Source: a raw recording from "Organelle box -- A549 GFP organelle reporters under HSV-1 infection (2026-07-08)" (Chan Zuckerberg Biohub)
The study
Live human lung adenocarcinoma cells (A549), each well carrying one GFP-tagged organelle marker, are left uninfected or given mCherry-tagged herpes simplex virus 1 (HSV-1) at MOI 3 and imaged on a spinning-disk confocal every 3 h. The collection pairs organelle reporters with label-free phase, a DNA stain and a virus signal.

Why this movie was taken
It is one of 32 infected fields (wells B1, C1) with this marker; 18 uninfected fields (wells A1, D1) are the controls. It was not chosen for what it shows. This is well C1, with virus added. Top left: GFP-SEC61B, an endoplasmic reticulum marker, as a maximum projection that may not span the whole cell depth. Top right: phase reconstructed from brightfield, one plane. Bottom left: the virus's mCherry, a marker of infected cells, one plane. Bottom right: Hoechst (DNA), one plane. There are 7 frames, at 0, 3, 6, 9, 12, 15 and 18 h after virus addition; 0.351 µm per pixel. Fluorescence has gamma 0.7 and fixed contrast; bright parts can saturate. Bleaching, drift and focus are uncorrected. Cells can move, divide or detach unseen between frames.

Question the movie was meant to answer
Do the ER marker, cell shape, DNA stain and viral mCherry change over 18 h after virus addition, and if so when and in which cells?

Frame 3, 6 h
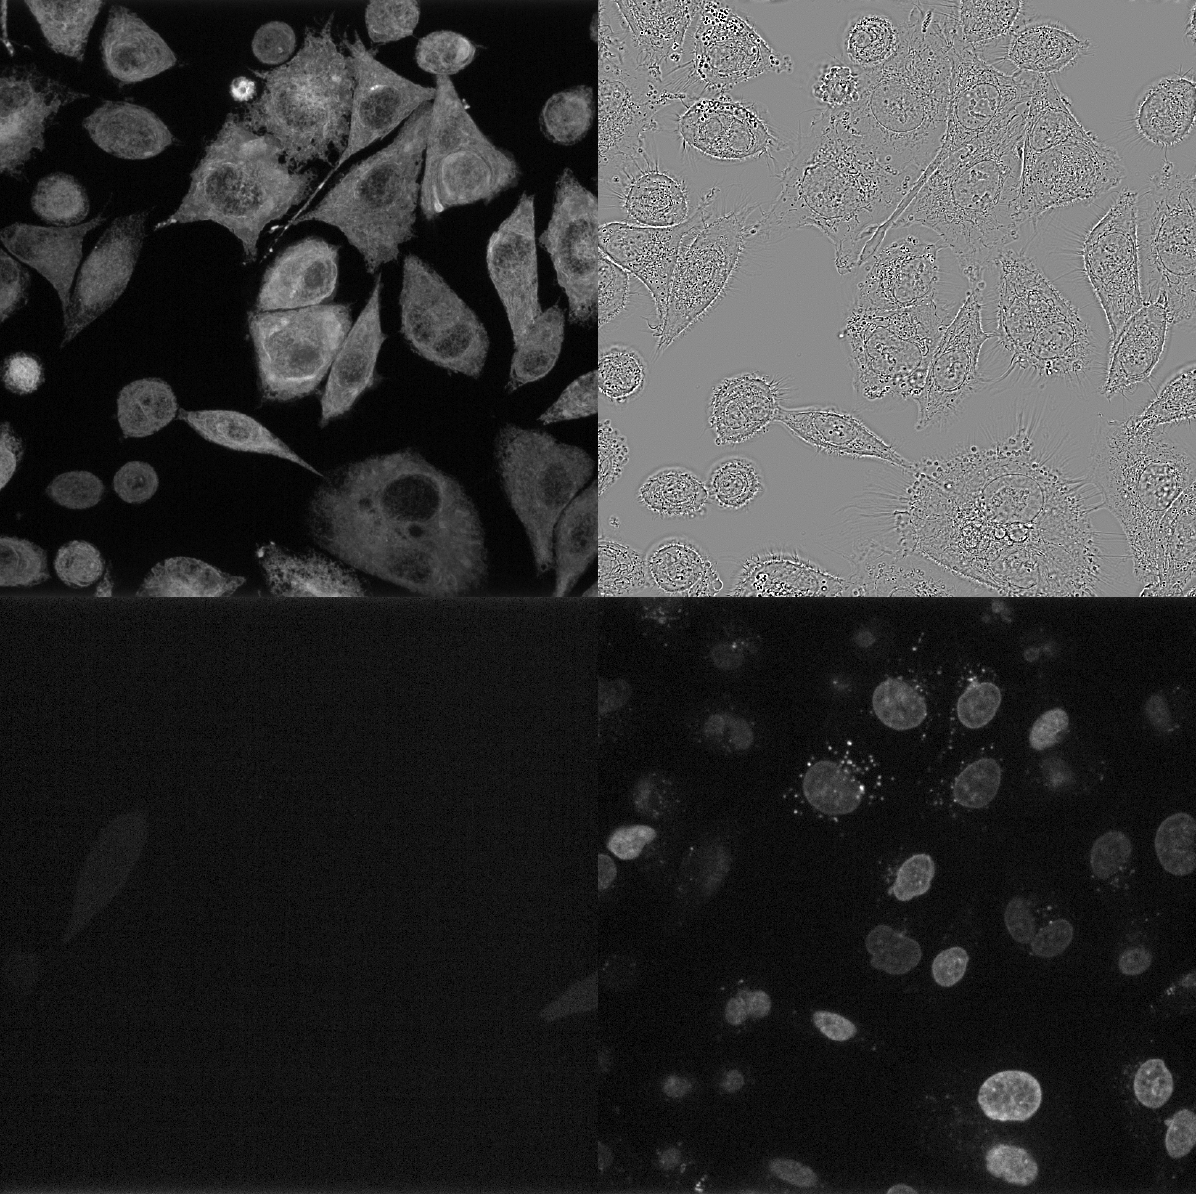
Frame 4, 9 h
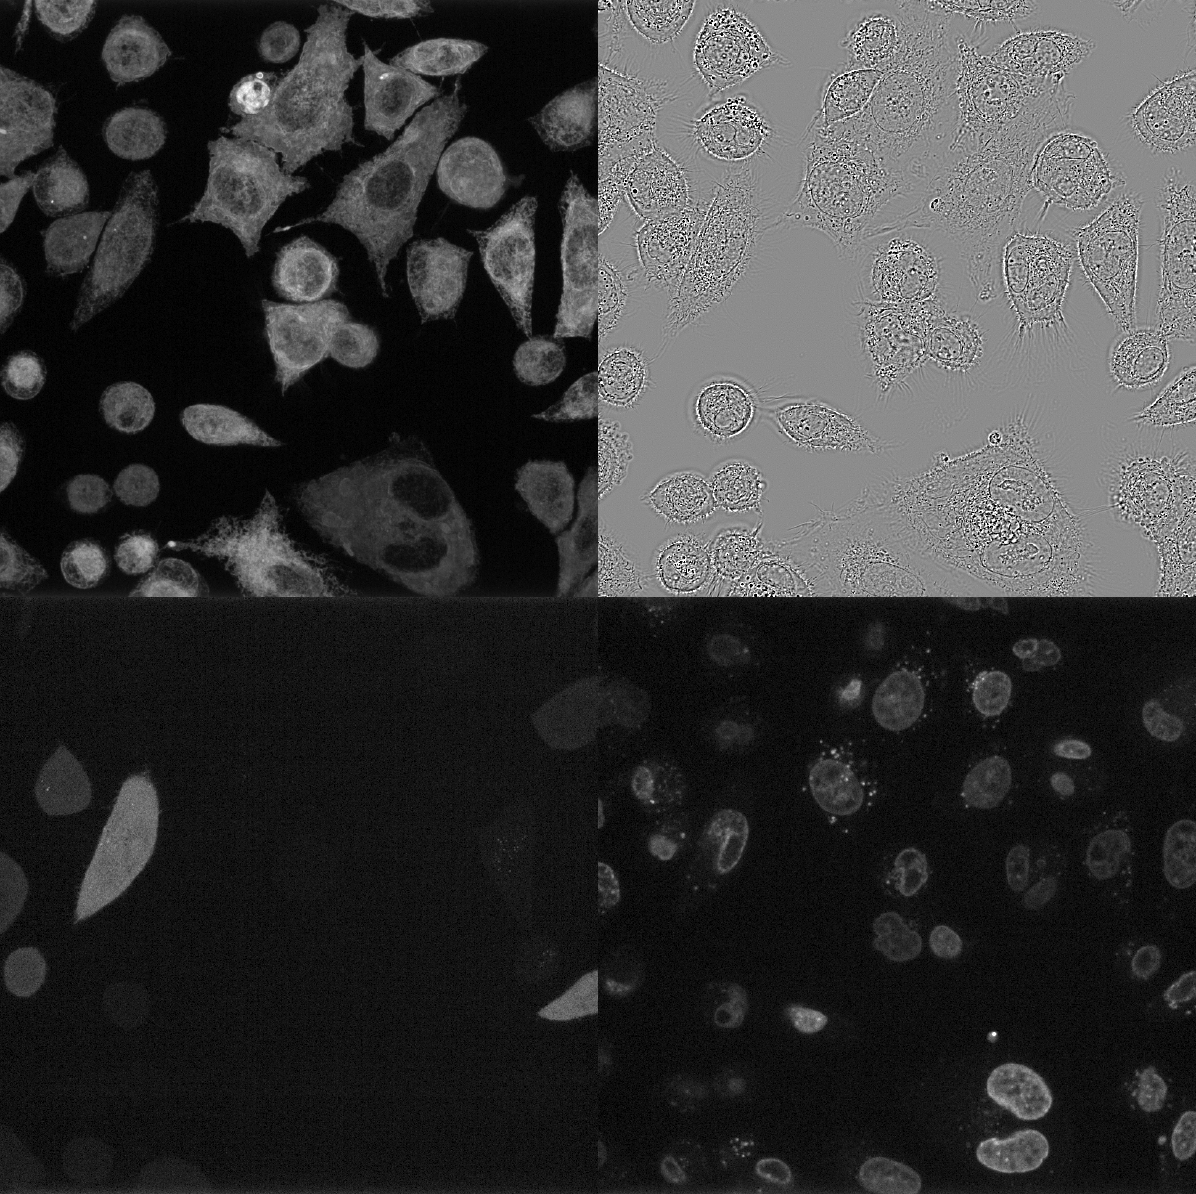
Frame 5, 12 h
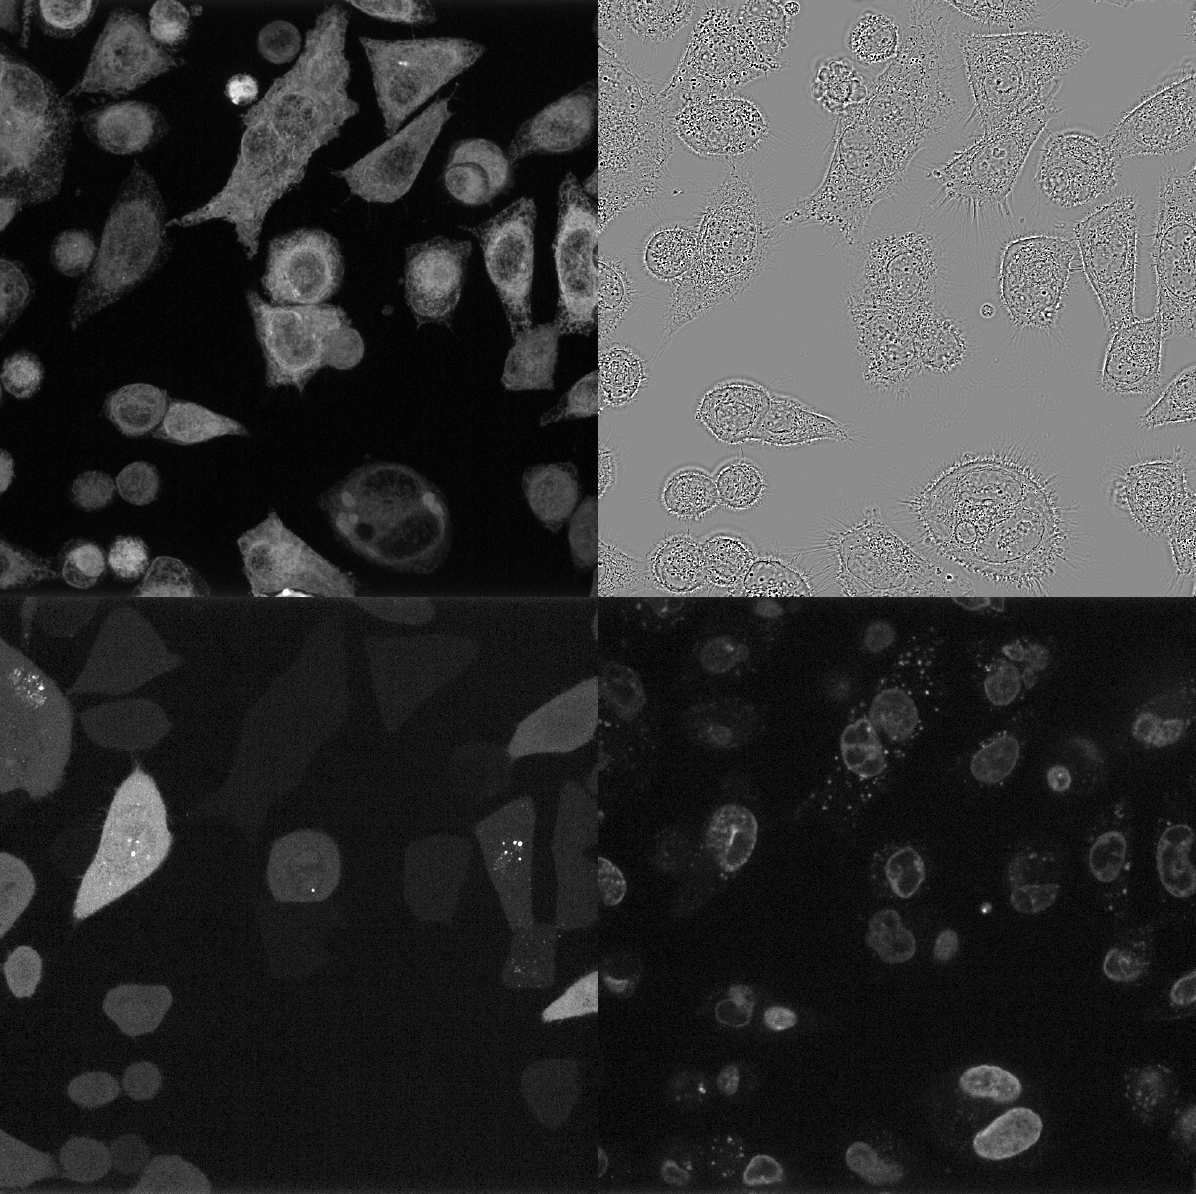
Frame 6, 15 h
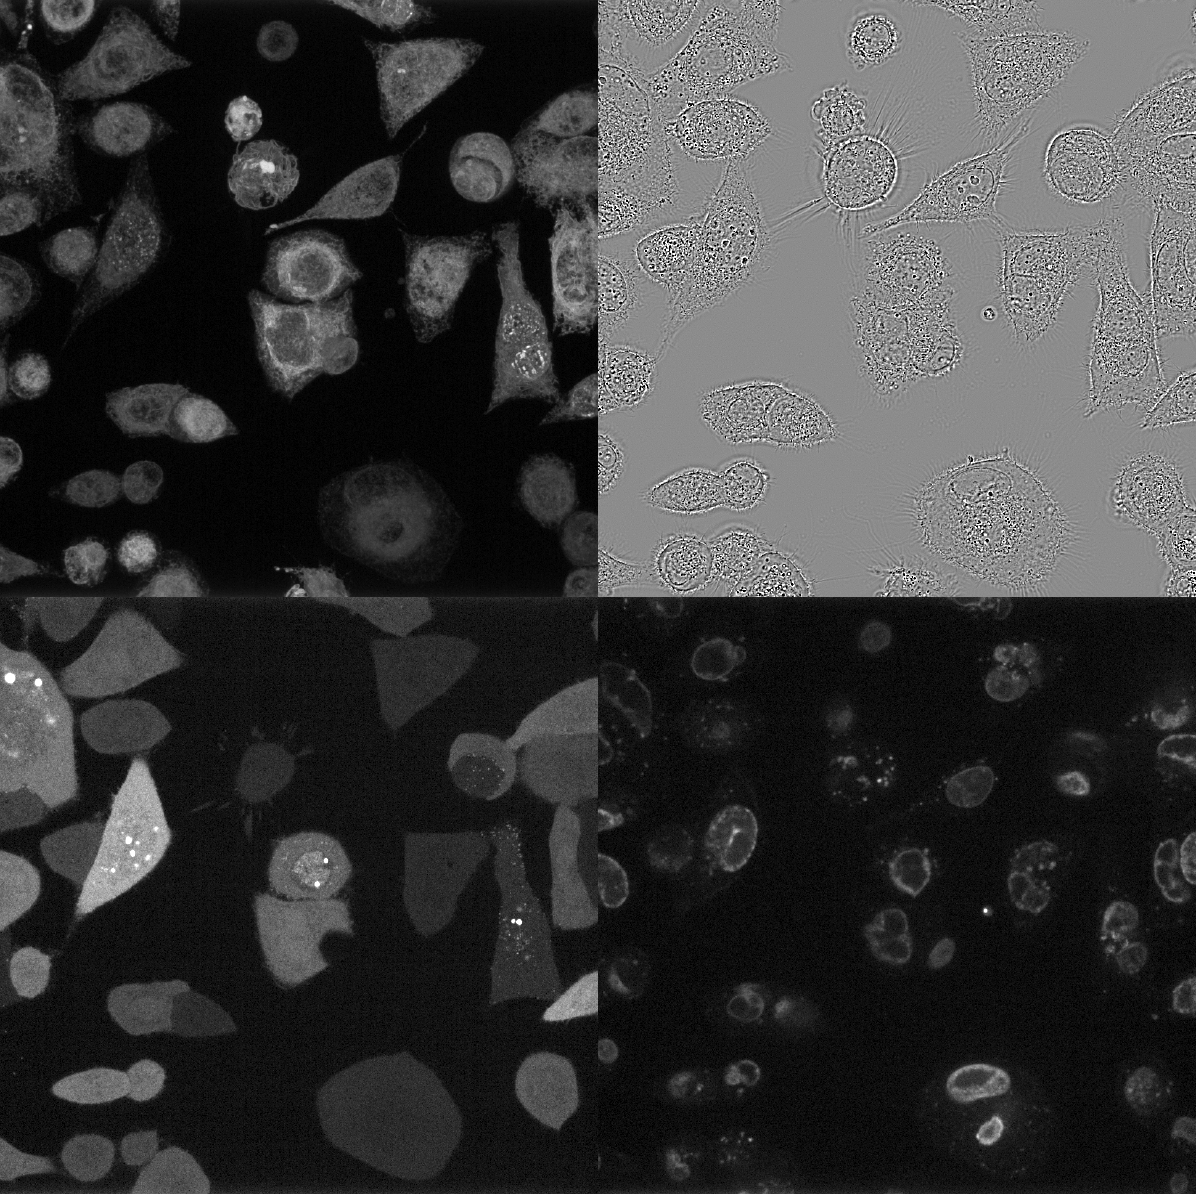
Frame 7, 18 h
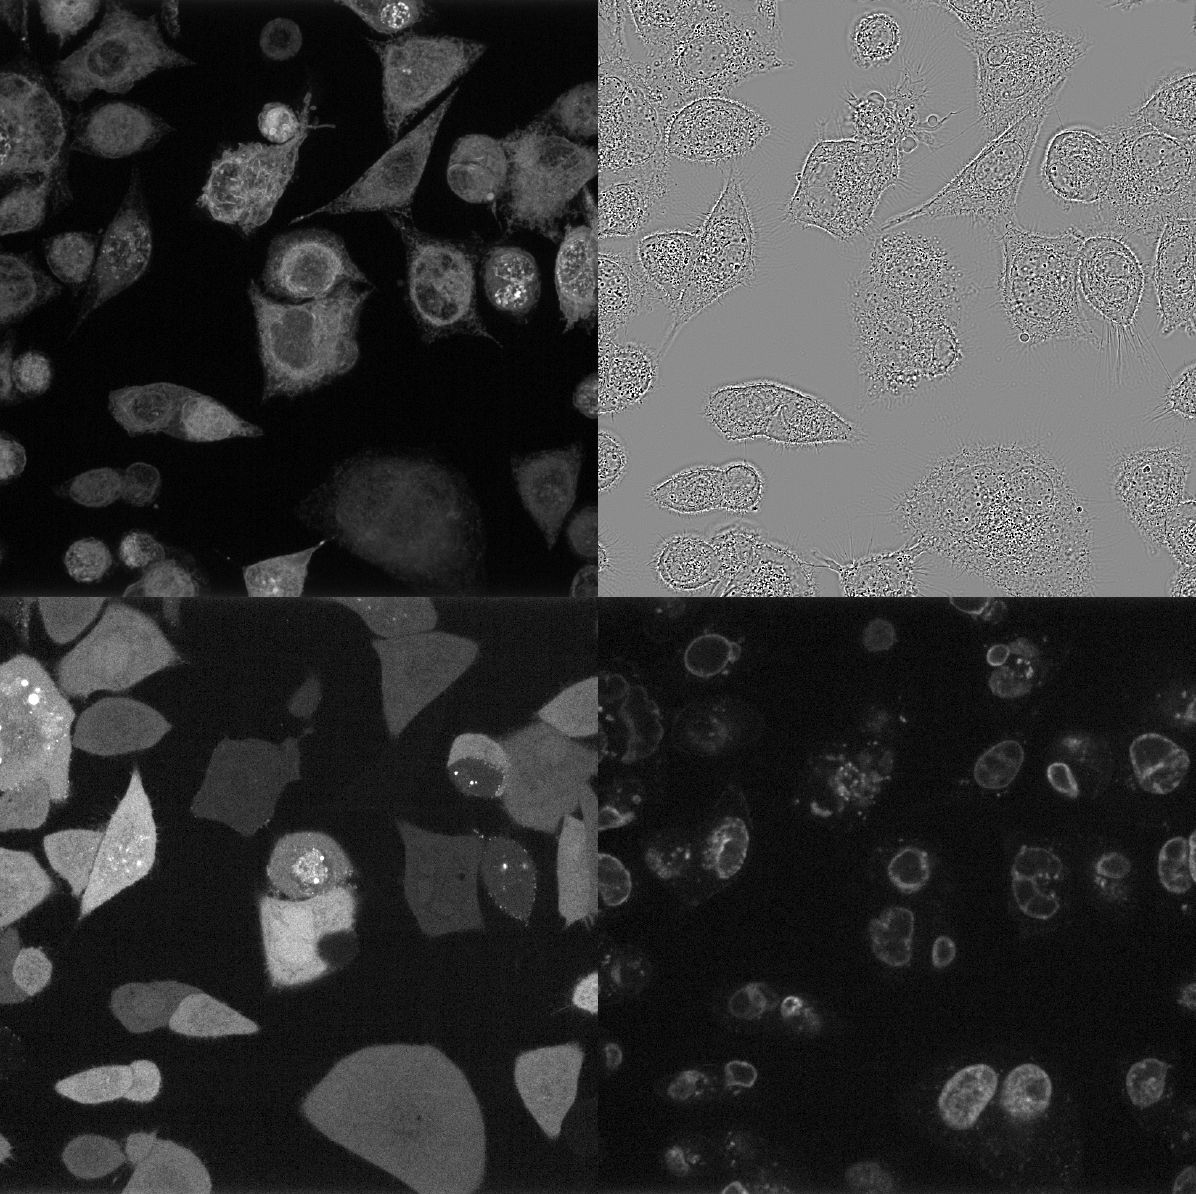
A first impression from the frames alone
Late SEC61B-rich bodies gather over nuclei of infected cells. Seen: discrete bright SEC61B bodies or patches appear over nuclei at 15-18 h in spread and contracted mCherry-positive cells, so rounding is not required. The summary reports them in both other infected fields and not over control nuclei. Known: SEC61B can reach the outer nuclear membrane, and HSV-1 egress reorganises the lamina into intranuclear protrusions in other work [PMC12548478]. Inference: the bodies are folded or stacked nuclear membrane or ER pushed into the nucleus. The projection cannot exclude ER lying above it.

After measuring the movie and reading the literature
ER marker clumps over nuclei in late herpes
Eighteen hours after herpes simplex virus was added, an endoplasmic-reticulum marker had gathered into small bright clumps over 50 of 139 nuclei in four infected fields, against 4 of 90 in two uninfected ones; whether the clumps lie in, on or just above the nucleus cannot be told from these flattened images.

What cannot be settled comes first. GFP is a maximum projection with no membrane marker or EM, so whether the SEC61B bodies lie in, on or above the nucleus is untested, as are cause and composition. The raw 3D stacks exist.

What is seen is solid. HSV-1 must move capsids through the nuclear envelope, which is continuous with the ER. Here, cells with ordinary lacy ER at 9 h carry bright grains and rods over their nuclei at 15 h, coarser at 18 h, while the cytoplasm turns smooth. All four infected fields show it, neither control does by eye. Positive nuclei rise from 1/152 at 0 h to 33/130 at 15 h and 50/139 at 18 h; controls give 1/88 and 4/90. The main movie is the weakest infected field, 7/40. Mask size does not explain it. Saturation is negligible. Projection could create the apparent nuclear location but not the difference from controls.

Several results limit the claim. Most nuclei in infected fields are negative. 7/42 low-mCherry nuclei are positive, and mCherry is a loose predictor (40/85 in the brightest class against 36/142). In 26% of positive nuclei the surround was as bright-spotted as the nucleus. An early global count and an early tally failed to separate conditions cleanly. Rounding is not required: spread cells are positive, while many contracted ones are negative.

On location, my first radial test failed its control: bright peaks hug the edge even more in uninfected nuclei, since the normal rim is bright. After subtracting the peaks in infected negative nuclei, 0.26-0.31 of the excess bodies lie in the outer sixth of the disc, with intervals above the 0.07 of a filled ellipsoid and 0.167 of a flat filled disc, and near a flattened shell (51 nuclei). A brighter rim in positive nuclei could still mimic this. I therefore favour envelope-attached folds, stacks or short invaginations at about 0.5, over deep intranuclear membrane (0.2) and condensed ER lying over the nucleus (0.2). The first reader's 'pushed into the nucleus' is neither shown nor excluded.

The nearest paper opened reports nuclear-rim ESCRT puncta in HSV-1, and invaginations only after ESCRT loss. Others link folds to Us3 loss or egress-complex overproduction, and ER condensation round the nucleus is cited as known. The paper cited by the first reader concerns KSHV, and the closest ER paper could not be read. What remains new is the live SEC61B pattern with its timing and frequency, in A549 cells and this virus of unstated genotype: a new case of a known kind.

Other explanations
1. Deep intranuclear membrane (the first reader's 'pushed into the nucleus'): about 0.2. For: known after ESCRT loss or in egress mutants. Against: background-corrected edge excess; no phase or Hoechst counterpart. Not excluded.
2. Clumped or vesiculated ordinary ER above or below the nucleus as ER condenses: about 0.2. For: projection; 26% of positive nuclei had no more hot signal than their ring; ER condensation round the nucleus is reported. Against: spread cells are positive, many contracted infected cells are negative, bodies often trace the nuclear outline.
3. SEC61B-GFP clusters, degradation bodies or nuclear-envelope autophagy: about 0.07; untested.
4. General dying-cell change: low. Controls contain few stressed cells, and no stressed uninfected control was available. 7/42 low-mCherry nuclei in infected fields are positive, which is early or weak infection, detector error, or an indirect effect.
5. Artefact (saturation, gamma, bleed-through, focus, mask size): below 0.03 for the existence of bodies; tested in checks. Projection could produce the apparent nuclear location, not the infected-control difference.

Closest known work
Nearest opened: PMC6107581. HSV-1 recruits CHMP4B-EGFP to puncta at the nuclear rim, with lamin and not with the ER protein calnexin; ESCRT depletion gives UL34/lamin puncta and inner-membrane invaginations at the rim and in the nucleus at 22 h. Same: late punctate change at the nucleus. Differs: the invaginations needed ESCRT loss, fixed HeLa cells, no SEC61B. Left as new: a live ER translocon marker forming such bodies without that perturbation.
PMC8412291 (opened): HSV-2 egress complex, overproduced, gives invaginations or outward protrusions; described as smooth at the rim in wild-type infection.
PMC6681629 (opened): EM, Us3-null HSV-1, nuclear membrane folds and invaginations.
PMC6406291 (opened): VAPB rises slightly at the envelope and labels virions in invaginations in wild-type HSV-1; calnexin's envelope:ER ratio is unchanged.
PMC12548478 (opened): a KSHV paper; intranuclear VAPA and nucleoplasmic reticulum increase. Its HSV-1 remark is a cited introductory sentence, so the first reader's citation is second-hand.
PMC9262197 (opened): cryo-soft-X-ray tomography; cites ER condensation round the nuclear rim.
PMC6080407 (opened): EM of nuclear envelope, ER and Golgi with virions.
PMC5446647 (UL34 and global ER architecture, found in the reference list of PMC9262197): not available, not read; the likeliest prior report. All were read as passages round search words, not whole.

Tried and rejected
Global spot density did not separate conditions: peripheral lacy ER dominates (98-B1_12-like values in controls, 88-109 in infected at 15-18 h per 1e4 px against 93-99). A first nuclear tally had 9/45 control positives in A1_7 and 6/51 in D1_4 at 18 h from mask edges; replaced by a check. The raw radial profile was withdrawn as evidence after its control and replaced by the background-subtracted one. 'Confined to the nucleus' was withdrawn (74%). Hoechst, mCherry and phase coincidence were null; the GFP check in that code was positive by construction (z=2.0), so it shows only that positions were read correctly. The bodies are not the mCherry foci. Ten searches found no paper on SEC61B nuclear bodies in HSV-1; matching covers titles and abstracts only.

